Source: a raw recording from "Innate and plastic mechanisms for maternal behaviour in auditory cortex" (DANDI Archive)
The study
Isolated mouse pups emit ultrasonic distress calls, and virgin females can learn to retrieve them while co-housed with a mother and litter. The authors imaged excitatory or inhibitory neurons in auditory cortex of female mice during tones, pup calls and tempo-morphed calls, to ask how much call sensitivity is innate and how experience and oxytocin shape it.

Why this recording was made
It is one of many. NV54 was imaged in stages (naive baseline, first retrieval, 24 h later, 6 days later); this is the 6-day stage, during prototypical calls (those with the most common interval between syllables; the session label lists 71b, j6a and 61f). Sound times are not stored. One grey panel shows in vivo two-photon imaging of a calcium indicator (type not recorded) in excitatory neurons; a cell brightens as calcium rises with firing. The clip covers 0 to 59.14 s, 232 frames about 0.26 s apart, from raw frames 873-1106 of 1220. A 3-frame running mean (0.8 s) blurs fast onsets. Contrast is fixed, gamma 0.7. Motion and bleaching are uncorrected, so shifts in position or focus can also change brightness. Scale is unknown; orientation may be rotated or mirrored. The excerpt was not chosen for its content.

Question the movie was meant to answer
Do any excitatory neurons change in brightness during this period of call playback, and if so which, when and how strongly?

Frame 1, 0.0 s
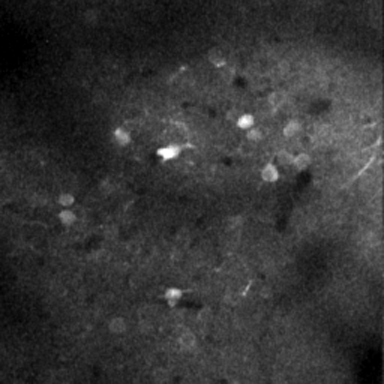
These are excitatory neurons in the auditory cortex of a living female mouse, six days after she first retrieved pups. Sound reaches them through thalamic and local cortical synapses; when they spike, voltage-gated channels admit calcium and the indicator brightens. In other cortical imaging, calcium rises within tens to hundreds of milliseconds and takes longer to clear, so brief firing leaves a transient that a 0.26 s sampling interval can usually catch. The recording asks which cells, if any, are driven by prototypical pup calls, against a background of spontaneous and inhibition-shaped firing.

At this moment roughly fifteen cell bodies stand out from a dim neuropil of fine dendrites and axons. Several are faint rings, as expected when indicator fills the cytoplasm but not the nucleus; others are filled. An irregular cell with a short process is by far the brightest, and a compact round cell is next. One frame cannot separate high calcium from heavy indicator expression, and filled, persistently bright cells are often over-expressing or unhealthy. Dark patches and bands are probably blood vessels, which hold no indicator and shade tissue beneath. The hazier, brighter neuropil on one side probably reflects uneven expression or depth. This is therefore a baseline, and evidence of activity must come from change within a cell.

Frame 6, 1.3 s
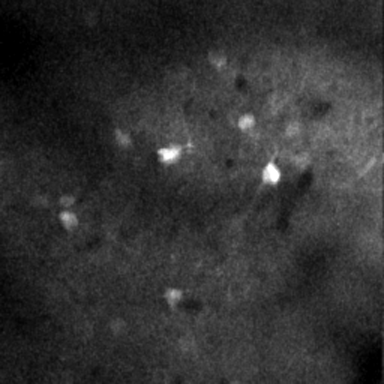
The pear-shaped neuron beside the dark, probable vessel is firing. Its soma more than doubles in brightness over 1.3 s and reaches the display ceiling, so the true rise is larger. Its tapering upper process and a thin lower one, probably apical and basal dendrites, brighten with it, as expected if back-propagating spikes open calcium channels through the whole cell.

Other neurons are losing calcium. The soma beside the spindle-shaped brightest cell drops by almost half, and the compact round neuron and the upper cell of the left-hand pair also fall by about a third, while fine dendrite or axon segments fade within half a second. This looks like clearance after earlier firing, which began before the clip.

The tissue also slides by a small fraction of a soma's width and softens slightly. Ringed neurons that otherwise change little lose only about 10-20% of their signal, and the vessel and small dark patches stay recognisable. Movement therefore contributes to small changes in this interval but cannot double one soma. With no sound times, the burst cannot be tied to a call.

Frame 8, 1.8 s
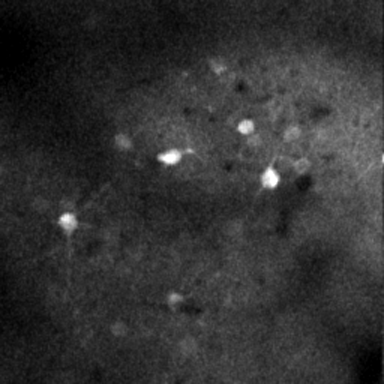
The lower neuron of the left-hand pair starts to fire. Its soma brightens about threefold within half a second, and a long, thin process below it and fainter side branches light up with it. These are probably dendrites, perhaps with an axon, and a simultaneous rise in soma and processes is what spike-driven calcium entry produces.

Its upper partner keeps fading, but that decline began at the start of the clip and continues smoothly, so it reads as calcium clearing in a separate neuron rather than one cell replacing the other. The soma beside the lower vessel also continues to lose signal.

The tissue slides by about a quarter of a soma's width here and blurs slightly. The ringed soma by the vessel and the dark vessel itself remain, so this movement explains softened outlines better than it explains a threefold rise in one cell.

The pear-shaped neuron stays near the display ceiling, consistent with continued firing, although clipping would hide small changes.

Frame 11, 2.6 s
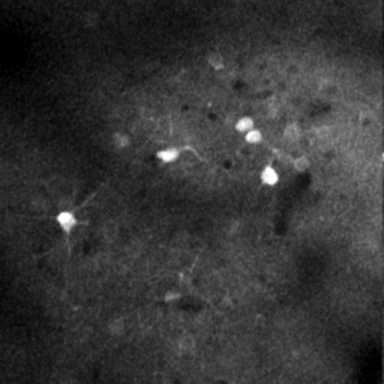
The lower soma of the touching pair fires a strong burst. It climbs about sixfold in 0.8 s, from a faint body to nearly the brightness of the compact round neuron against it. The running mean would stretch a sharper onset, and the rise is far larger than any change in ringed neurons nearby.

The lower left neuron, whose rise began near 1.3 s, reaches its peak and now shows dendrites radiating in several directions, as expected if calcium rises through the whole cell. Fine branches also appear near the soma by the lower vessel while that soma keeps fading; they probably belong to another active neurite rather than to this cell.

The vessel beside the pear-shaped neuron occupies the same continuous band as at the start, and the small dark patches keep their places. The imaging plane is therefore close to its earlier level, which leaves calcium as the simplest cause of these rises. The pear-shaped neuron stays saturated, so its firing probably continues.

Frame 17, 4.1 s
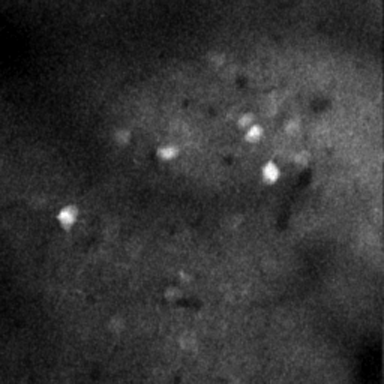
Firing in the touching pair is out of step. The lower soma reaches saturation by about 3.3 s, and a thin dendrite lights up from it toward the ringed soma by the vessel, while the compact round neuron loses nearly half its signal by 4.1 s. Each soma keeps its own place, so this reads as one neuron bursting while its neighbour clears calcium, not as a plane moving from one to the other.

A branched neurite near the lower vessel brightens to about 3.3 s and then fades, probably a dendrite or axon with its own brief calcium rise.

In the last half second processes across the field weaken together and outlines soften as the tissue shifts briefly sideways. The ringed soma by the vessel does not dim, so this blur accounts for lost fine detail and perhaps part of the lower soma's quick drop, but not for the compact round neuron's steady decline. The pear-shaped and lower left neurons remain bright, consistent with continued firing or slow clearance.

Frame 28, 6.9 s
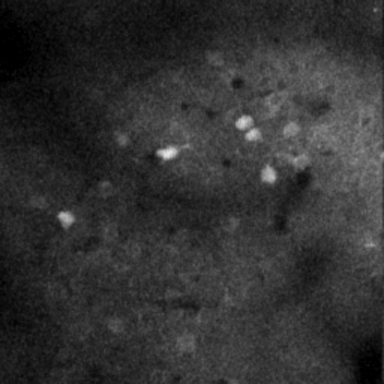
The compact round neuron fires again while several others clear calcium. It rises nearly threefold between about 4.4 and 5.1 s, peaks near 5.4 s and then falls, and the spindle-shaped neuron roughly doubles to a peak near 5.9 s as its bent process reappears. These are separate bursts half a second or more apart.

The lower cell of the touching pair, the pear-shaped neuron and the lower left neuron fall in the same interval, the last two to about half their brightness. The pear-shaped neuron declines smoothly over more than two seconds, as expected when firing tapers and calcium is pumped out. The soma by the lower vessel gives a small second rise near 4.9 s before fading.

The brief shift at 4.1-4.6 s settles by about 5 s, and the vessel, small dark patches and ringed somata look as they did before it. With those landmarks back in place, opposite changes in neighbouring cells are better explained by independent firing than by depth.

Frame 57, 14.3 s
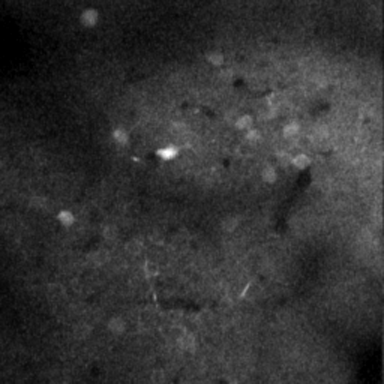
Four well-separated neurons start new calcium rises within about a second, between 7.9 and 8.7 s: the spindle-shaped, uppermost and lower left neurons and a far soma near the corner. The spindle-shaped cell saturates near 9.5 s with branching dendrites that fade before its soma. Shared synaptic drive is possible, but such a group could also arise by chance. The tissue makes a brief movement just before, near 7.7 s. In other mice, small body twitches occur spontaneously or after sounds (PMC13326863), so a call, arousal or coincidence could all fit.

The touching pair and pear-shaped neuron meanwhile fade, and the pear-shaped cell falls to less than half, close to exponentially with a time constant near 4 s. It becomes a faint ring, as expected when cytoplasmic calcium returns to rest. Ringed neighbours and the vessel hold steady, so this is calcium falling.

Smaller events follow: the far soma fires again near 12 s, the compact round neuron brightens briefly near 13.6 s, and the soma beside the spindle-shaped cell about triples by 14.1 s. Fibres that appear by 14.3 s are probably active neurites.

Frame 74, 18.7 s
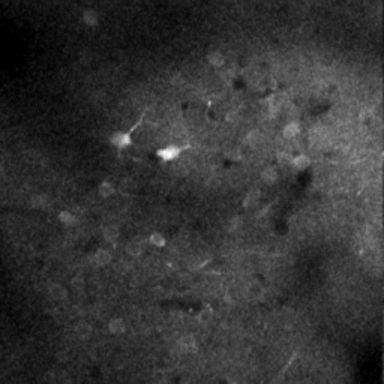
A second neuron beside the spindle-shaped cell fires a burst. It brightens about fivefold from 17.9 to 18.7 s, together with a thin oblique process, probably a dendrite, and a shorter one opposite. It is probably not the soma that brightened at 14.1 s: that first neighbour fades until about 17.2 s, and the new signal is centred about half a soma's width away, where the dendrite leaves. Two overlapping neurons explain this off-centre rise better than a new slice through one.

Smaller cells join in. A ringed soma above the lower vessel brightens roughly threefold, another faint ring with a process appears, and scattered fibres light up, so a burst of local activity is plausible. The spindle-shaped neuron gave a modest rise of its own at about 15.9-16.4 s.

The touching pair, uppermost and lower left neurons keep fading as calcium clears. The vessel remains one continuous band and the small dark patches stay put throughout, so the imaging plane is essentially unchanged.

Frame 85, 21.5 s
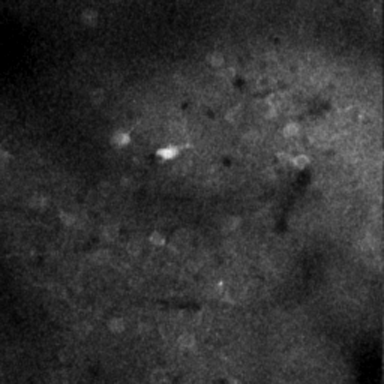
The second neighbour, the neuron with the oblique dendrite, is clearing calcium after its burst. Soma and dendrite fade together over nearly three seconds, the soma by over a third, until only a short, faint stub of the dendrite remains. The thin dendrite disappears sooner than the soma, as expected for a small compartment with more membrane per volume.

The ringed soma above the lower vessel declines more slowly, and the spindle-shaped neuron gives a small bump near 20 s before dimming. The pear-shaped neuron rests as a faint ring, cytoplasm around an indicator-poor nucleus. The vessel band, small dark patches and ringed somata keep their places, so these decays do not need a depth change.

Above the lower vessel, a bright punctum with a thin neurite beside it rises about fivefold to 20.2 s and then fades. It is probably an active varicosity or a short stretch of neurite with a calcium transient, because the pyramid-shaped cell next to it hardly changes. No call response is established.

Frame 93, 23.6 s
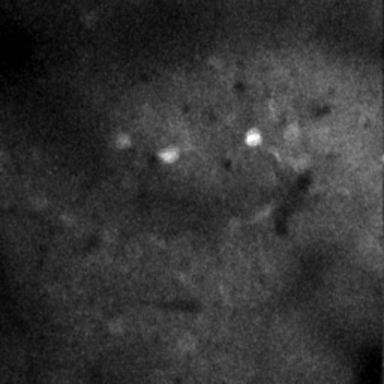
The lower neuron of the touching pair fires a second strong burst. It is barely visible at 22.3 s, then rises about ninefold to near saturation by 23.3 s and stays bright. Its position identifies it as the cell that burst near 3 s; the compact round partner above it is now almost invisible, as expected if that cell's calcium is at rest. I call it the round neuron from here.

A curved neurite lights up with it, running from its edge toward the ringed soma by the vessel along the same path as at 3.3 s, so it is probably this cell's dendrite. Soma and dendrite rising together favour spikes. An oblique fibre beside the vessel brightens earlier and is probably a separate neurite.

The tissue shifts slightly and blurs from about 23 s, but the soma had already begun to rise by 22.8 s, and the vessel band, dark patch and ringed neighbours remain in view. A small movement cannot produce a ninefold rise in one soma. The spindle-shaped neuron continues its slow decline.

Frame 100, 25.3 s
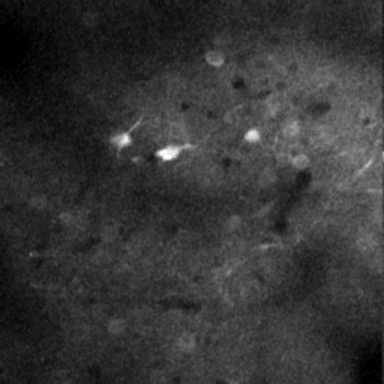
The second neighbour fires again. Its soma and oblique dendrite brighten together from about 24.3 s, nearly threefold by 25.1-25.3 s, with the same branch and the same off-centre position as at 18.7 s. Repetition of the whole pattern, soma plus dendrite, points to one neuron bursting twice.

Others follow within a second. The spindle-shaped neuron climbs by about half from 24.8 s with its process, and the uppermost soma begins to brighten as a clear ring at 25.3 s, its dark centre probably the nucleus. Fibres near the lower vessel brighten around 24.3 s as well. This run of onsets could reflect shared input, but nothing here identifies its source.

The round neuron peaks near 24.3 s, then falls by nearly a third while its dendrite fades, as calcium clearance and tapering firing predict.

A small movement near 23.8 s has largely settled by about 25 s, and the vessel and ringed somata are back in register, so a return to an older depth is not needed to explain these rises.

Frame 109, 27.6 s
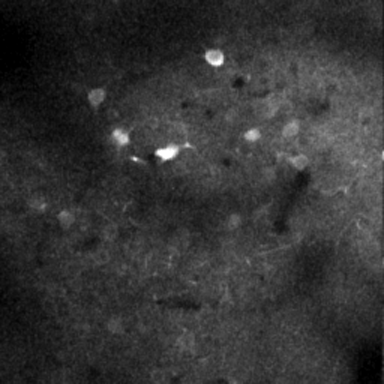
The uppermost neuron fires a sustained burst. From a soma that was barely visible at 24.6 s it brightens about ninefold, mostly between 25.6 and 26.1 s, and stays bright to 27.6 s. It keeps its place, size and dimmer centre, probably the nucleus, as expected when calcium rises in the cytoplasm.

The spindle-shaped neuron bursts too: two dendrites rising from its soma and process are clearest at 26.1 s and then fade while the soma stays saturated. In other cortex, calcium signals decay faster in dendrites than in the soma (PMC6974354), so this order fits one burst in one cell.

Activity then passes to others. The first neighbour brightens about threefold by 27.1 s while the second neighbour and its oblique dendrite decline, which confirms two overlapping cells. A short neurite segment below them brightens with it. A far-left soma, hardly visible before, appears from about 26.9 s. The round and pear-shaped neurons show no rise, and the vessel and ringed somata hold, so a field-wide focus change is not the cause.

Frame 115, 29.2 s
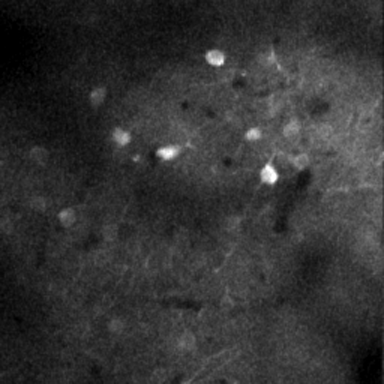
The pear-shaped neuron beside the vessel fires its second burst. It is barely visible at 27.6 s, a faint ring by 28.2 s and nearly saturated by 28.9 s, a rise of at least sevenfold by 29.2 s. Its upper, probably apical, dendrite and a thin lower process appear during the steep part, as expected if spikes raise calcium throughout the cell. Its soma and both processes lie where they did during the first burst.

Smaller rises occur at about the same time. The uppermost neuron gains a little more signal near 28.2 s and then declines, and the lower left neuron about triples briefly at 27.6-28.2 s before fading. The spindle-shaped neuron, its first neighbour and the short neurite segment all dim as calcium clears.

The vessel band, small dark patches and ringed somata keep their places through the steep phase, and the tissue moves only slightly. The new fibres elsewhere are therefore probably active neurites, and a depth change is an unlikely cause of the pear-shaped cell's rise.

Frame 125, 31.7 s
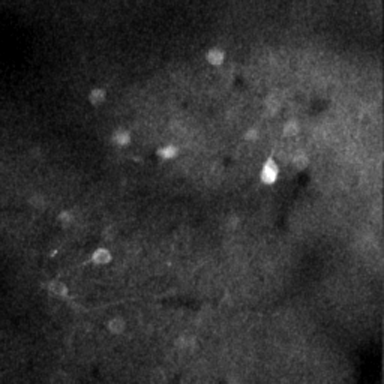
A ringed neuron in the lower left fires a brief burst. It is a faint outline at 30.5 s, brightens about ninefold by 31.2 s as a sharp ring with a process, probably a dendrite, and is already fading by 31.7 s. The dark middle is probably a nucleus without indicator, so the ring is calcium rising in the cytoplasm. Fast rise and immediate decay are the form of a calcium transient.

A second ringed soma below it starts to brighten at 31.7 s, with a punctum and a long neurite nearby, so local activity continues about a second later in a neighbour.

The pear-shaped neuron stays saturated while its long lower process, traceable far below the soma at 29.7-30.2 s, disappears. Dendritic calcium clearing first would give this order. The spindle-shaped, round and uppermost neurons decline smoothly, as they were doing before.

The tissue starts a brief sideways movement only at about 31.7 s, after the first ringed neuron has peaked, and steady ringed somata elsewhere hardly dim. It softens outlines without explaining either rise.

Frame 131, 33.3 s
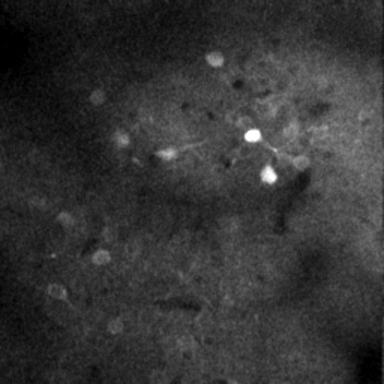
The round neuron fires its third burst. It stays faint until 32.5 s, then rises about sevenfold to saturation by 33.3 s, a climb the running mean may have stretched. A process leaves its soma, bends, and runs toward the ringed soma by the vessel, along the same path as in its burst near 23.3 s, so soma and dendrite again fill with calcium together.

The compact round partner shows only a weak ring against its edge by 33.3 s, a far smaller rise. These touching neurons therefore do not simply share one strong input.

The second ringed neuron at lower left peaks with its process at 32.3 s and then fades quickly, following its upper neighbour, which had peaked about a second earlier. Both behave as short calcium transients.

The tissue moves sideways by up to a quarter of a soma's width, most near 32.3 s, and is settling when the round neuron takes off. The vessel and ringed somata reappear in the same form. The pear-shaped neuron remains bright but loses its upper dendrite as calcium clears.

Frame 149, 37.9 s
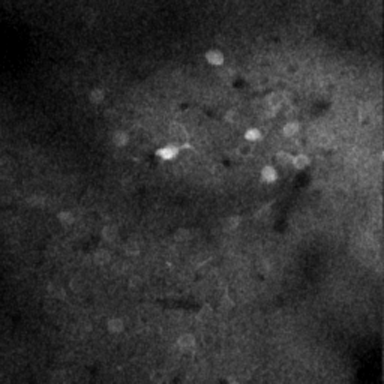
The round and pear-shaped neurons are lowering their calcium after bursts. The round soma holds near saturation until about 35.6 s, then falls to about half by 37.9 s; its bent dendrite is already fading at 34.8 s. Faster clearance in the dendrite fits this order, and clipping hides the start of the soma's decline. The pear-shaped cell falls smoothly by about half over the interval and loses its tapered top as its dendrite returns to rest.

Two other neurons rise against this trend. The uppermost cell and the spindle-shaped cell both brighten at about 34.6-35.3 s, each by roughly 1.7-fold, and the spindle-shaped cell rises again at 37.4-37.9 s after a dip near 37.1 s. These are probably short bouts of firing riding on slower decays, and the first pair may share input.

The lower left ringed neurons fade to rest. The small dark-centred ring between the two declining cells is probably a resting neuron that becomes easier to see as they dim. The vessel, dark patches and ringed somata are steady, so depth change is not needed.

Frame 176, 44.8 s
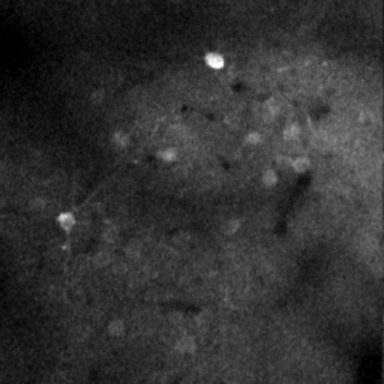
The uppermost neuron fires a strong burst. It fades slowly until 42.5 s, then rises about fivefold by 43.5 s to saturation around a dimmer, probably nuclear, centre, and is still very bright at 44.8 s. Its outline and place hold, and the vessel band, the ringed somata beside it and the dark patches look the same before and after the jump, so depth change does not explain it. Faint processes beside the soma fit calcium entering its dendrites too.

The lower left neuron follows about two seconds later. It is only a faint soma at 43.5 s and by 44.8 s it is bright, with a long oblique dendrite and a beaded process below, so calcium is rising through the whole cell. Fibres lighting up far away are probably other active neurites.

The spindle-shaped, round and pear-shaped neurons decline by about half over the whole interval, while the ringed soma by the vessel holds. That is calcium clearing in cells that fired earlier, not a general loss of signal. Without sound times, neither rise can be tied to a call.

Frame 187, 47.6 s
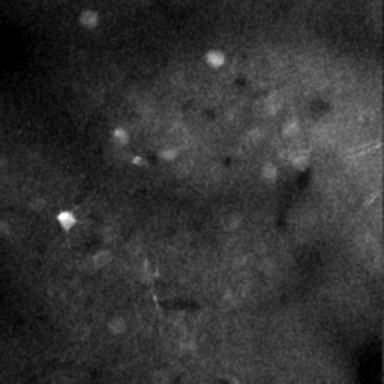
The lower left neuron's burst reaches its peak. Its soma climbs to saturation by 45.3-45.6 s while the ringed somata and the vessel band barely change, and dendrites radiating in several directions are clearest at 45.3-45.8 s. The dendrites then fade while the soma stays near saturation, as expected from faster clearance in thin processes; measured against its resting state the soma has risen more than tenfold.

The uppermost neuron is already clearing calcium. It still looks bright at 46.1 s because of clipping, but it falls steadily from about 44.3 s, to near half by 47.6 s.

The first neighbour of the spindle-shaped cell brightens at 46.3-46.9 s, in its usual place beside the quiet second neighbour, which accounts for the off-centre look. A short neurite segment close to it begins to rise about a second earlier, and a faint line joins them by 47.1 s. It may be a dendrite of this cell receiving input before the soma fires, although another neuron's neurite is possible. A distant soma near the corner starts its own rise at about 46.9 s.

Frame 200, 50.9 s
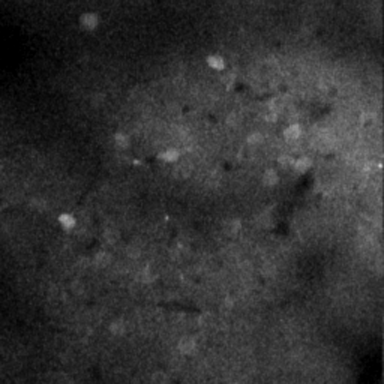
The lower left neuron is ending its burst. Its soma falls from saturation to less than half over about three seconds, close to exponentially with a time constant near 4 s, while the ringed somata by the vessel hold. Tapering firing and calcium clearance would do this, and its angular outline with dendrite stubs becomes round as the dendrites return to rest. The uppermost neuron and the first neighbour also decline by over a third.

Activity shifts to the neuropil. A beaded, branching neurite above the lower vessel brightens to a peak at 48.1-48.6 s, scattered fragments follow around that vessel by 49.2 s, and nearly all fade by 50.4 s. The clustered rise and fall, beside a vessel and ringed somata that stay recognisable, is probably calcium in active dendrites or axons. A soma near the far corner peaks near 48.4 s as well.

The tissue makes small sideways movements near 48.1 and 50.9 s, which may blur fine processes. The oval soma, the spindle-shaped cell, gains only slightly from 50.4 s, too little to call a burst.

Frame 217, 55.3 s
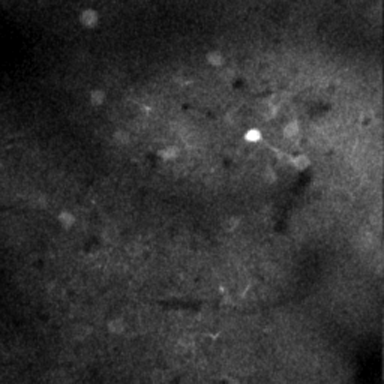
The round neuron fires its fourth burst. Its soma stays faint but visible through 53.3 s, brightens sharply by 53.8 s and is saturated by 54.0-55.3 s, a rise of at least sevenfold, while the vessel bands, small dark patches and ringed somata hold their places. Its bent dendrite lights up with it toward the soma at the vessel's end, as calcium entry throughout the cell would produce. Position and dendrite match its earlier bursts near 3, 23.3 and 33.3 s. Clipping hides the true size.

A far-left soma, barely visible at 51.7 s, is bright by 52.5 s with a short process, then fades through 55.3 s. This is its second transient after the one near 27 s, with a rise of half a second and a decay of a second or two. Bright puncta and fragments near the lower vessel brighten around 52 s and fade again, probably active neurites.

The lower left and uppermost neurons keep dimming as their bursts end, and the soma near the far corner gives a small second rise near 55 s. None of these rises can be matched to a call.

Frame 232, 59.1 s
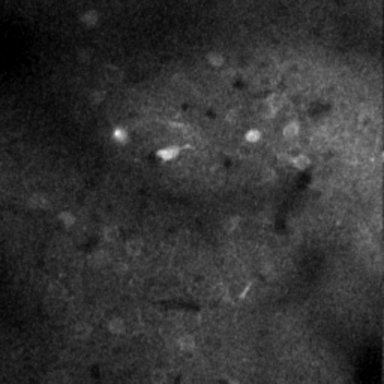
The spindle-shaped neuron fires a burst. Its soma goes from faint at 55.3 s to saturated by 56.6 s, a rise of about fourfold, when dendrites light up above it and a thin process below, as expected if spikes raise calcium throughout the cell. The finest branches mostly fade by 57.3 s, while the soma stays bright and declines slowly. The vessel band, small dark patches and ringed somata hold, so drift explains this poorly.

The round neuron is clearing calcium: its dendrite fades by 56.6-57.3 s and its soma falls to about half its peak among stable landmarks. The far-left soma also keeps fading.

By 59.1 s the first neighbour of the spindle-shaped cell brightens sharply, in the same place as at 27.1 and 46.9 s, while the second neighbour with the oblique dendrite stays quiet. Firing is likely, and the off-centre look comes from the two cells overlapping. The clip thus shows several staggered, cell-specific rises, but without sound times they may be call-evoked or spontaneous.

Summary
Excitatory neurons in auditory cortex combine thalamic and local input; when they spike, calcium enters and the indicator brightens. Here at least thirteen somata brighten at different times, typically within 0.5-1.5 s, and fade over several seconds, while many faint, ringed neurons change little. The pear-shaped neuron fires at 0.3-1.3 and 28.2-29.7 s. The round neuron, the lower cell of the touching pair, fires near 2.0-2.8, 22.8-23.3, 32.8-33.3 and 53.5-54.0 s. The uppermost rises most at 25.3-26.4 and 42.8-43.5 s, the lower left at 1.3-2.3 and 44.5-45.6 s, and the spindle-shaped repeatedly, including 8.2-9.0, 24.8-25.9 and 55.6-56.3 s. Two overlapping neurons lie beside it: one, with an oblique dendrite, fires at 17.9-18.7 and 24.3-25.1 s, the other mainly near 27, 46.9 and 59 s. Vessels, small dark patches and ringed somata keep their form throughout. The tissue makes brief sideways movements of up to about a quarter of a soma's width, which blur fine processes but settle within a second or two.

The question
Yes: several neurons change brightness individually, very probably through firing. Rises are about five- to ninefold in the uppermost neuron's main bursts, seven- to tenfold in the round neuron, up to about eleven- and thirteenfold in the pear-shaped and lower left neurons, and 1.4- to fourfold in the spindle-shaped one. Neurons that never fire visibly stay within about 30% of their mean. Clipping makes the larger rises minimum values. Four neurons start within about a second near 8 s, but randomly shifted onset times give as large a group about a quarter of the time. Onsets fall near the small movements slightly more often than expected, too weakly to rely on; in other mice, twitches can be spontaneous or triggered by sound (PMC13326863). Without sound times, the movie cannot show whether calls evoked any of these rises.

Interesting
1. The round neuron bursts four times, while its touching partner fires early (near 4.4 and 13.1 s), rises only weakly near 33 s, and is at rest at 25.3, 37.9 and 59.1 s. Neighbours may receive different input or inhibition. Independent activity is highly likely; preference for calls is unknown. Imaging with sound times and repeated calls would test it.

2. Several somata stay bright for seconds while their dendrites fade sooner, as in the lower left neuron (45.3-47.6 s), the round neuron (33.3-35.6 s) and the spindle-shaped cell (56.6-57.3 s). In another cortical area, dendritic calcium signals were faster than somatic ones (PMC6974354). Continued somatic firing is the alternative; confidence is moderate, because saturation hides somatic decay. Fast unsaturated imaging with cell-attached recording could separate them.

3. A short neurite near the lower vessel is visible at 0.0 s, near 14, 52 and 55 s, and at 59.1 s in the same place, but fades between those times while nearby cells and the vessel stay in view. It is probably intermittently active; confidence is moderate, because a thin process is sensitive to small movements. A calcium-independent second label would settle this.

